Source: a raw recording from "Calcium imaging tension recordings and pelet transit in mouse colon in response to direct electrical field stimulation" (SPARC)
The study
The authors excised the whole colon from adult mice, flushed it, kept it in oxygenated Krebs-Ringers at 35 degrees, and stimulated it electrically to study colonic motility. They recorded tension, pellet transit, and calcium in interstitial cells of Cajal (ICC), cholinergic neurons and nitrergic neurons.

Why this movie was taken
It is one of many raw recordings, not chosen for what it shows, and may be uneventful. Kit-positive ICC express the calcium sensor GCaMP6f (grey, brighter when calcium rises). The middle colon is imaged while the proximal colon is stimulated (20 Hz, 10 s). The file name suggests a 20x objective and perhaps a female about 90 days old. Single widefield panel, so out-of-focus light is included. 479 frames, each the mean of 5 raw frames, cover 0 to about 120 s if 0.05 in the file name means seconds per raw frame (about 0.25 s per shown frame); briefer events are blurred. Stimulus onset is not clearly stated, and the spatial scale is uncertain. Movement and bleaching are uncorrected, so tissue shift or focus change can alter brightness. One contrast for the whole movie, gamma 0.8.

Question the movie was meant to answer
Does calcium in ICC of the middle colon change during a recording with proximal stimulation, and if so when, where and in what pattern?

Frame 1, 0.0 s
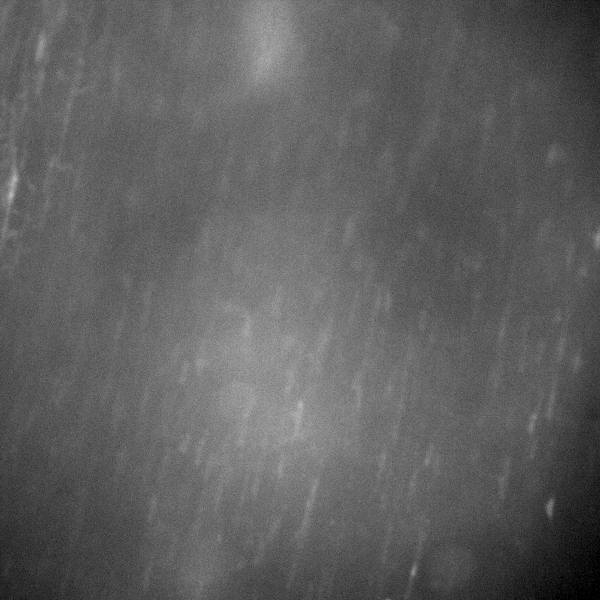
The middle colon wall holds a network of Kit-positive interstitial cells of Cajal (ICC), electrically coupled to smooth muscle and contacted by enteric nerves. The thin, parallel, spindle-like cells here lie along one muscle layer. They could be intramuscular ICC, or the ICC at the submucosal border of the circular muscle, which pace the mouse colon at about 15 cycles per minute [PMC7806270]. A few side branches near one edge could belong to more branched ICC, such as those at the myenteric plexus.

In other work, calcium enters colonic pacemaker ICC through voltage-gated channels and is also released from the endoplasmic reticulum. It opens Ano1 chloride channels, and the inward current depolarises the coupled muscle and promotes contraction. Acetylcholine and tachykinins from excitatory motor neurons increase this activity; nitric oxide suppresses it through cGMP. Stimulating the proximal colon therefore tests whether pathways running down the gut excite, inhibit or sequentially do both to ICC some distance away. In a published study with the same 10 s, 20 Hz stimulus, it was given 30 s into the video [PMC11937701], so this moment probably precedes it.

Most ICC stand only slightly above the diffuse background, so GCaMP6f reports no field-wide calcium rise. The branched cells at one edge and a few segments at the opposite edge are brighter. They may be active, or may simply hold more sensor or lie in better focus; one frame cannot tell, so I do not take this as a resting baseline.

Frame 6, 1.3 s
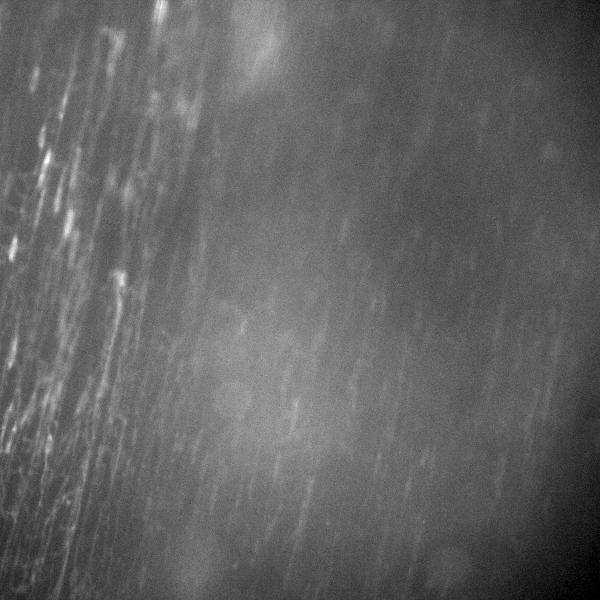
A calcium rise is spreading through the ICC network as a front, recruiting cells one after another rather than all at once. The front first involves the branched cells at one edge, then runs along the parallel cells and sideways from row to row, so by 1.3 s about a third of the field is lit and the cells ahead remain dim. Many early cells stay bright, so recruitment outpaces recovery.

This order suggests regenerative spread through the electrically coupled ICC–muscle network, probably with depolarisation opening calcium channels and triggering store release. Sequential activation by excitatory nerves is also possible, and nothing here links the wave to stimulation. Tissue ahead of the front shifts slightly toward the active side, perhaps as contraction starts; a focus change could exaggerate the front.

A few isolated segments on the far side fade meanwhile. They could be the last cells of an earlier wave that was leaving as this one entered, or separate local calcium transients ending.

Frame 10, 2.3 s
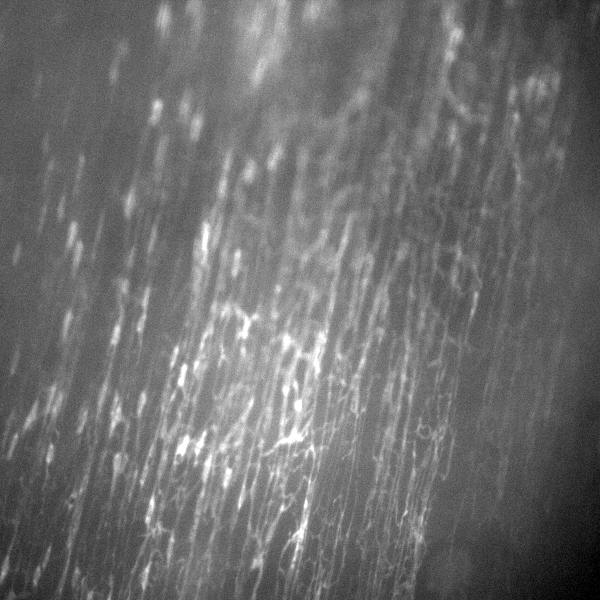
The calcium wave has crossed into the middle of the field and beyond, while the first-recruited ICC are already recovering, so the wave has both a front and a trailing edge. Long stretches of parallel cells light almost together, while activity passes more slowly from row to row. That suggests fast coupling along the cells and slower, bundle-by-bundle spread across them. The lower front advances little in the last quarter second, perhaps a delay at a bundle boundary.

Within newly recruited bundles, a faint rise first outlines many thin processes; then thicker segments and junctions, probably cell bodies, brighten strongly. Depolarisation-driven calcium entry followed by store release could explain this order, though GCaMP cannot separate them. Behind the front, fine processes dim first, leaving isolated spindle-shaped bodies, perhaps because thin processes clear calcium faster.

Branched, looping ICC now appear across the field, correcting my suggestion that they lay near one edge. Their joint recruitment supports coupling, but shared nerve input remains possible.

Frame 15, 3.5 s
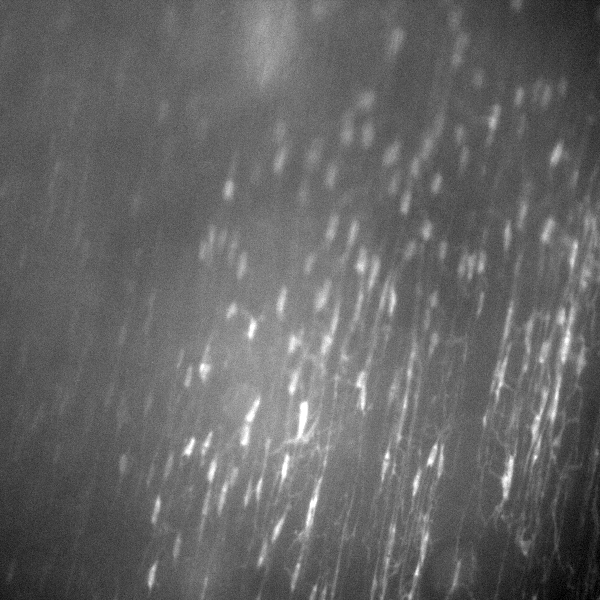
The calcium wave reaches the last ICC bundles on the far side while the network behind it recovers, so the active zone has moved on rather than simply widened. The front had stalled beside a narrow strip with few visible ICC. The bundles beyond it were dim at 2.3 s, appeared faintly a quarter second later and were strongly active by 3.0 s. The strip itself stays dark, which supports my bundle-boundary delay: the signal probably crosses through coupled muscle, sparse bridging processes or ICC in another plane, although shared nerve drive could also recruit both sides.

Recovery sweeps in the same order as recruitment. The first-activated cells are now near background, and mid-field cells have largely lost their process signal while their spindle-shaped bodies stay bright. Each ICC therefore seems to run a transient of perhaps one to two seconds, probably ended by store reuptake, calcium extrusion and repolarisation. The field shifts slightly toward the newly active bundles, consistent with weak contraction or passive pull.

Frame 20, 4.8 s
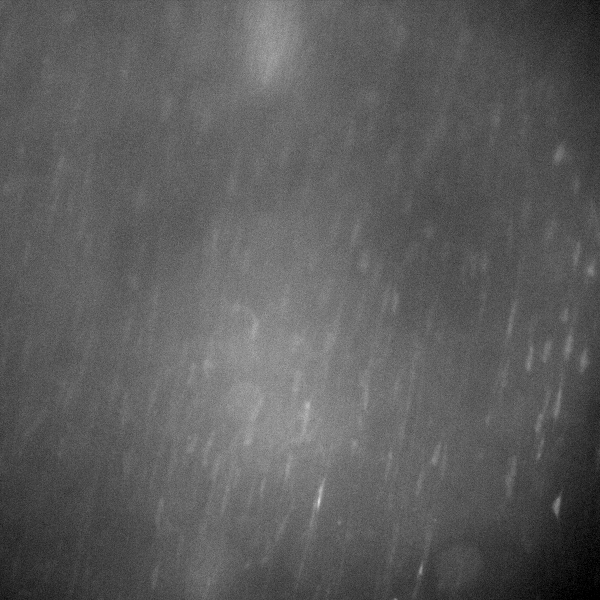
The calcium wave is ending: the ICC network clears its calcium, and no second front is visible yet. Mid-field ICC, already losing their process signal at 3.5 s, fall close to background by about 4.3 s. The far bundles, recruited last, still have bright bodies then and fade mostly by 4.8 s. That lag matches the order of recruitment, so each cell probably times its own recovery. A single inhibitory signal, such as nitric oxide reaching all cells at once, fits less well, although it could still hasten recovery.

The far bundles repeat the earlier sequence, their fine branches vanishing by about 4.3 s while spindle-shaped bodies persist, and their roughly two-second transient supports my estimate. A triangular ICC at the far margin stands out around 4.0 s and remains visible, making it one of the last cells to recover. The same cell was bright when the recording began, so an earlier wave was probably just leaving the field at 0 s. Short bright segments also persist in two mid-field cells, perhaps slower clearance or continued local store release.

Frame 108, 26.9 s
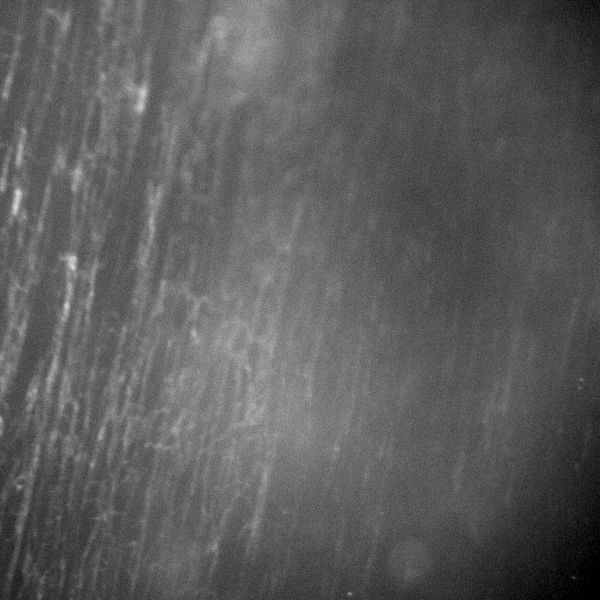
The ICC network is firing repeated calcium waves, one about every 5 s. After the first wave, others peak near 7.5, 12.5, 17.7 and 22.8 s, and the next front is part-way across at 26.9 s. All enter from the same side as the first wave. Nearly all visible ICC light by 22.6 s; processes then dim before bodies, and most cells rest around 25.1–25.6 s before the next front appears.

The triangular far-margin ICC again recovers late, so its timing looks reproducible. This order and rhythm favour a pacemaker outside the field spreading through coupled cells, although rhythmic nerve input remains possible. About 12 waves per minute falls within the 8–22 per minute reported for calcium waves in ICC at the submucosal border of mouse colonic circular muscle [PMC7806270], so these cells may be that pacemaker network rather than intramuscular ICC.

The delay from one side of the field to the other is about 1.5 s in the first waves and nearer 1.1 s by 22.8 s, so conduction or wave angle already varies without any sign of stimulation. Motion smears active cells at 22.1 s, consistent with contraction. At similar recovery phases (4.8 and 24.6 s), the tissue has shifted toward the wave's entry side, perhaps through tone or drift.

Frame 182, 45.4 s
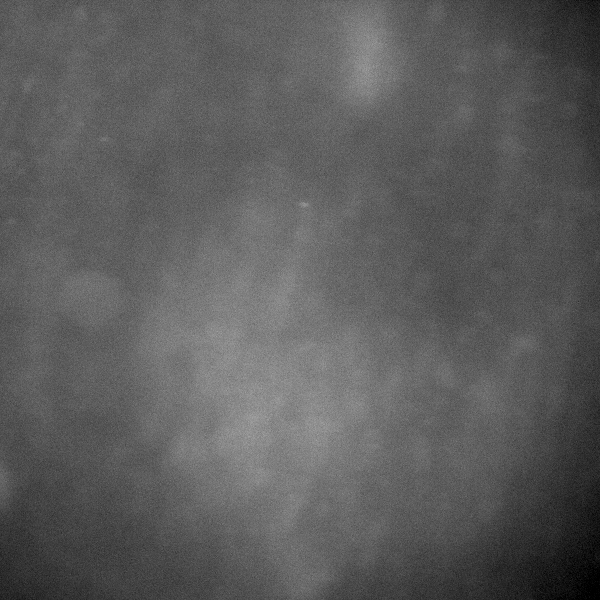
A large contraction probably moves this segment while the ICC keep cycling. Waves peak at 27.8, 33.2, 38.0 and 42.5 s; the 5.35 s gap before 33.2 s is the longest so far and the 4.45 s gap before 42.5 s the shortest. The tissue creeps away from the waves' entry side from about 31 s, lurches the same way from about 38 s until it lies roughly a quarter of the field away at 42 s, and is moving back at 45.4 s, when the network rests again.

In a published protocol with this stimulus, pulses run from 30 to 40 s and movement starts a few seconds after onset to just after the end [PMC11937701]. Cholinergic and nitrergic neurons in two companion recordings light at the shown-frame number that is 31 s here. The long cycle and movement are therefore probably evoked, with brief inhibition and then excitation as one explanation; stretch could add to the later speeding.

The wave after the lurch recruits cells much faster. Faint processes appear in separate bundles at 41.2 s and nearly the whole field is active by 41.9 s, a side-to-side delay of about 0.5 s against 1.2 s just before. The old direction persists: far-side bodies light and fade last, around 44.2–44.9 s. Other cells and depths have come into view, so the brighter wave need not mean more calcium per cell, and bodies blur partly from defocus.

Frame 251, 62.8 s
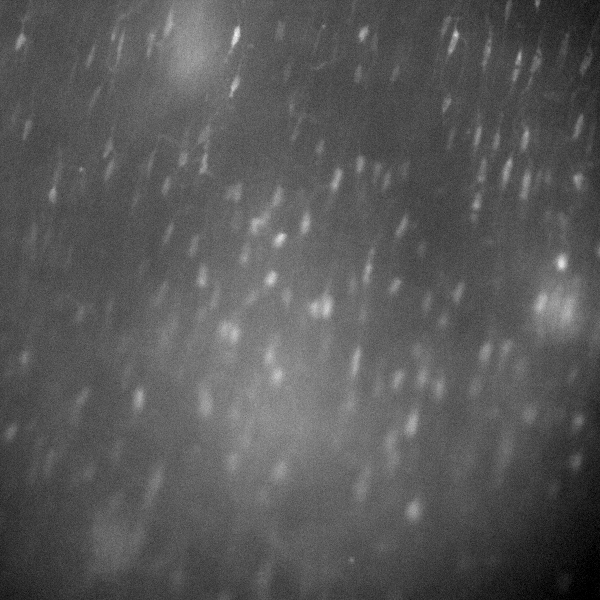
The ICC network is cycling faster, as the segment relaxes or is pulled back after its large movement. Waves peak near 47.5, 52.2, 56.8 and 61.1 s, so the interval shortens from 5.0 to 4.4 s, against about 5.1 s before the movement. The tissue returns across the cells' long axis until about 50 s, passes its starting position and settles displaced toward the side where waves enter, perhaps through altered tone or contraction elsewhere along the gut.

The cells rest around 59.2–59.7 s. At 60.3 s fine processes light on one side while the opposite side stays almost dark, and by 61.0 s nearly the whole field is active. The waves still enter from the original side, but the delay across the field falls from about 0.8 s at 47.5 s to 0.4 s at 61.1 s. Recruitment is thus becoming nearly simultaneous, through faster conduction, additional starting sites or a changed wave angle. Excitatory transmitter left from an evoked contraction, or stretch, could raise ICC excitability; neither is measured here.

By 62.3–62.8 s the processes are mostly dark while the spindle-shaped bodies stay bright and even sharpen, so defocus alone cannot explain why processes fade first. Different cells may now be in view, making amplitude comparisons unsafe.

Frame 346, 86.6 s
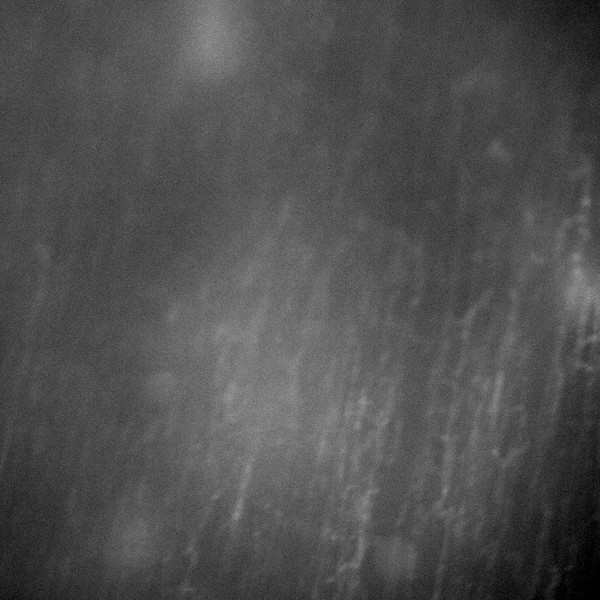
The ICC network keeps firing every 4.3–4.6 s, but the side that leads each wave gradually reverses. At 65.4 s the original entry side still leads by about 0.3 s; around 74 s the two sides light almost together; by 83 s the opposite side leads by about 0.2 s. At 81.8 s faint fine processes on that new leading side start the cycle, processes across the field follow by 82.3 s, and nearly all bodies are active at 83.1 s. Processes again fade first, leaving bodies at 84.4 s and a near-resting network by 86.1 s. At 86.6 s, branched processes on the new side start the next wave.

One fixed pacemaker site therefore does not fit. Dominance probably drifts among several ICC sites, as in isolated colonic ICC networks whose frequency is steady while the order of activation varies [PMC7806270]. Changing nerve input or stretch could also choose the leader. The drift takes several cycles, which argues against a single abrupt switch.

From about 70 s, in most cycles, the tissue shifts slightly one way as calcium rises and then farther the other way as it falls, mostly across the cells' long axis, and it creeps back toward its starting position. That timing fits contraction followed by relaxation, though tension was not measured here.

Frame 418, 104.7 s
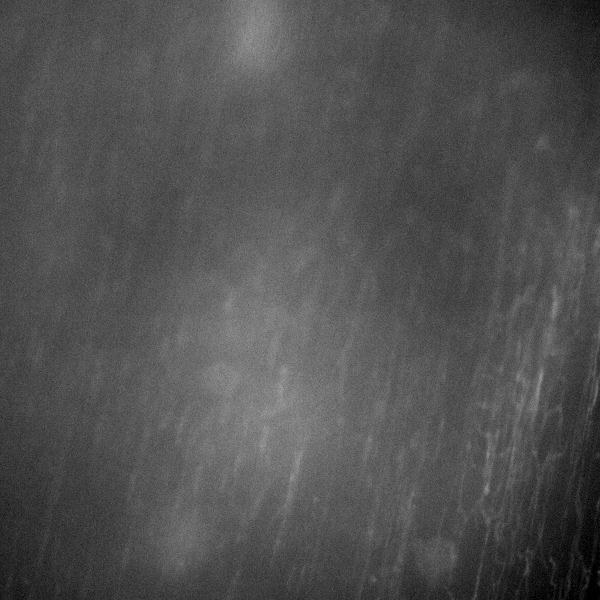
The ICC network is still pacing about every 4.6 s, now led steadily by the side opposite the original entry side. That lead is about 0.5 s in the waves near 92, 97 and 101 s, and by 104.7 s processes there start another. The previous front is only part-way across the field at 100.4 s, but nearly all visible ICC are active by 101.2 s, so spread remains faster than in the first wave. Recovery follows the same direction: bodies on the leading side are mostly dim by 102.9 s, while far-side bodies last until about 103.4 s. A new dominant pacemaker site on that side fits, although rhythmic nerve input could do the same.

The same bodies stay bright and sharp, almost without moving, while their processes go dark from 101.7 to 102.4 s. Processes also light first, so much of this could be an earlier transient rather than faster clearance: half-height durations are about 1.5–1.8 s in both, at most slightly shorter in processes.

Jerks smear the cells near 91 and 96 s, and in those cycles the tissue moves one way as calcium rises and back as it falls, much as before. In the 101 s cycle it hardly moves. Equal calcium waves thus go with unequal movement, so visible shift is a poor gauge of ICC drive.

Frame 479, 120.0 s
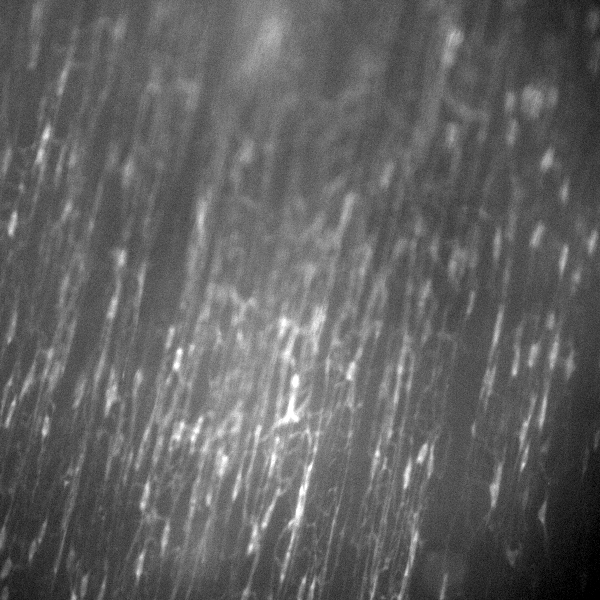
The ICC network is still pacing as the recording ends, with waves peaking near 106.0, 110.7 and 115.4 s and another nearing its peak at 120.0 s. Recovery leaves central and upper-middle bodies active longest, until about 117.5 s. The bundle that has led recent waves starts again by 118.2 s and is strongly active at 118.7 s. By 119.5 s the opposite side is also lit while the upper-middle cells lag; most visible ICC are active by 120.0 s. The waves near 106, 111 and 115 s share this order: the leading side fires first, the opposite edge next, and the centre last, about 0.3 s after that edge. A single front crossing the field is therefore too simple. A second entry point, a front curving round outside the view, or shared nerve drive could explain it.

One central branched ICC shows the intracellular sequence clearly: its branches and junction light at 119.5 s, its elongated body by 120.0 s, and in the preceding cycle that body outlasted its branches. This fits rapid calcium entry in processes followed by larger store release in the body.

The interval is about 4.7 s, still shorter than the 5.1 s of the opening waves. Recognisable cells lie almost where they began, so the opposite leading side is not simply different tissue in view.

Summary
The ICC of the middle colon work as a rhythmic network. Calcium rises in fine processes, then in spindle-shaped bodies, and the bodies recover last. In other work, ICC at the submucosal border of the circular muscle fire such waves at 8–22 per minute and drive the coupled muscle [PMC7806270]; these may be the same cells. Twenty-five waves peak, and a 26th is nearing its peak at the end, with none missing. They come every 5.1 s or so until 38 s, about every 4.35 s at 61–79 s and every 4.6–4.7 s afterwards. The first waves cross from one side with a delay of about 1.5 s. From about 38 s the tissue lurches roughly a quarter of the field away from that side, turns at 42 s and recoils past its start by 50 s. The first wave after the lurch crosses in about 0.5 s. The delay then shrinks to nothing near 74 s and reverses, so the opposite side leads by 0.5–0.6 s at the end. By 120 s recognisable cells are back near their starting places.

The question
Calcium in these ICC changes throughout, as recurrent waves, and proximal stimulation probably altered their timing. The file gives no onset, but a published protocol with this stimulus delivers it 30–40 s into the video [PMC11937701]. Cholinergic and nitrergic neurons in companion recordings light at the frame number that is 31 s here. The cycle ending at 33.2 s is the longest early one (5.35 s); the large movement follows, then faster recruitment and shorter intervals. Two companion ICC recordings show the same long cycle, movement and later speeding. The response is a modest shift in timing, with no lasting silence or plateau. Brightness cannot be compared across the movement, because depth and focus changed. Without a stimulus mark or unstimulated control, cause remains probable, not proven.

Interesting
1. The leading side reverses gradually over 60–90 s, and late waves reach the centre last, so several sites probably compete to lead. In isolated ICC networks the order of activation also varies at steady frequency [PMC7806270]. I am sure of the reversal, not of its cause. Wide-field activation maps with and without tetrodotoxin would test it.

2. A possible pause of a fraction of a second precedes a 10–15% faster rhythm. Nitrergic inhibition followed by excitation, or stretch after the contraction, could do this. I am confident of the speeding and less so of the pause, since early cycles vary by 0.1–0.2 s. A stimulus mark, repeated trials, a nitric oxide synthase blocker, atropine and controlled stretch would separate these.

3. Processes light first and fade first, while bodies stay sharp. Half-height durations are similar, about 1.5–1.8 s, so processes may mainly start earlier rather than clear faster. I am confident of the order, not of the mechanism. Faster confocal imaging with T- or L-type channel, IP3-receptor or SERCA blockers would test it.

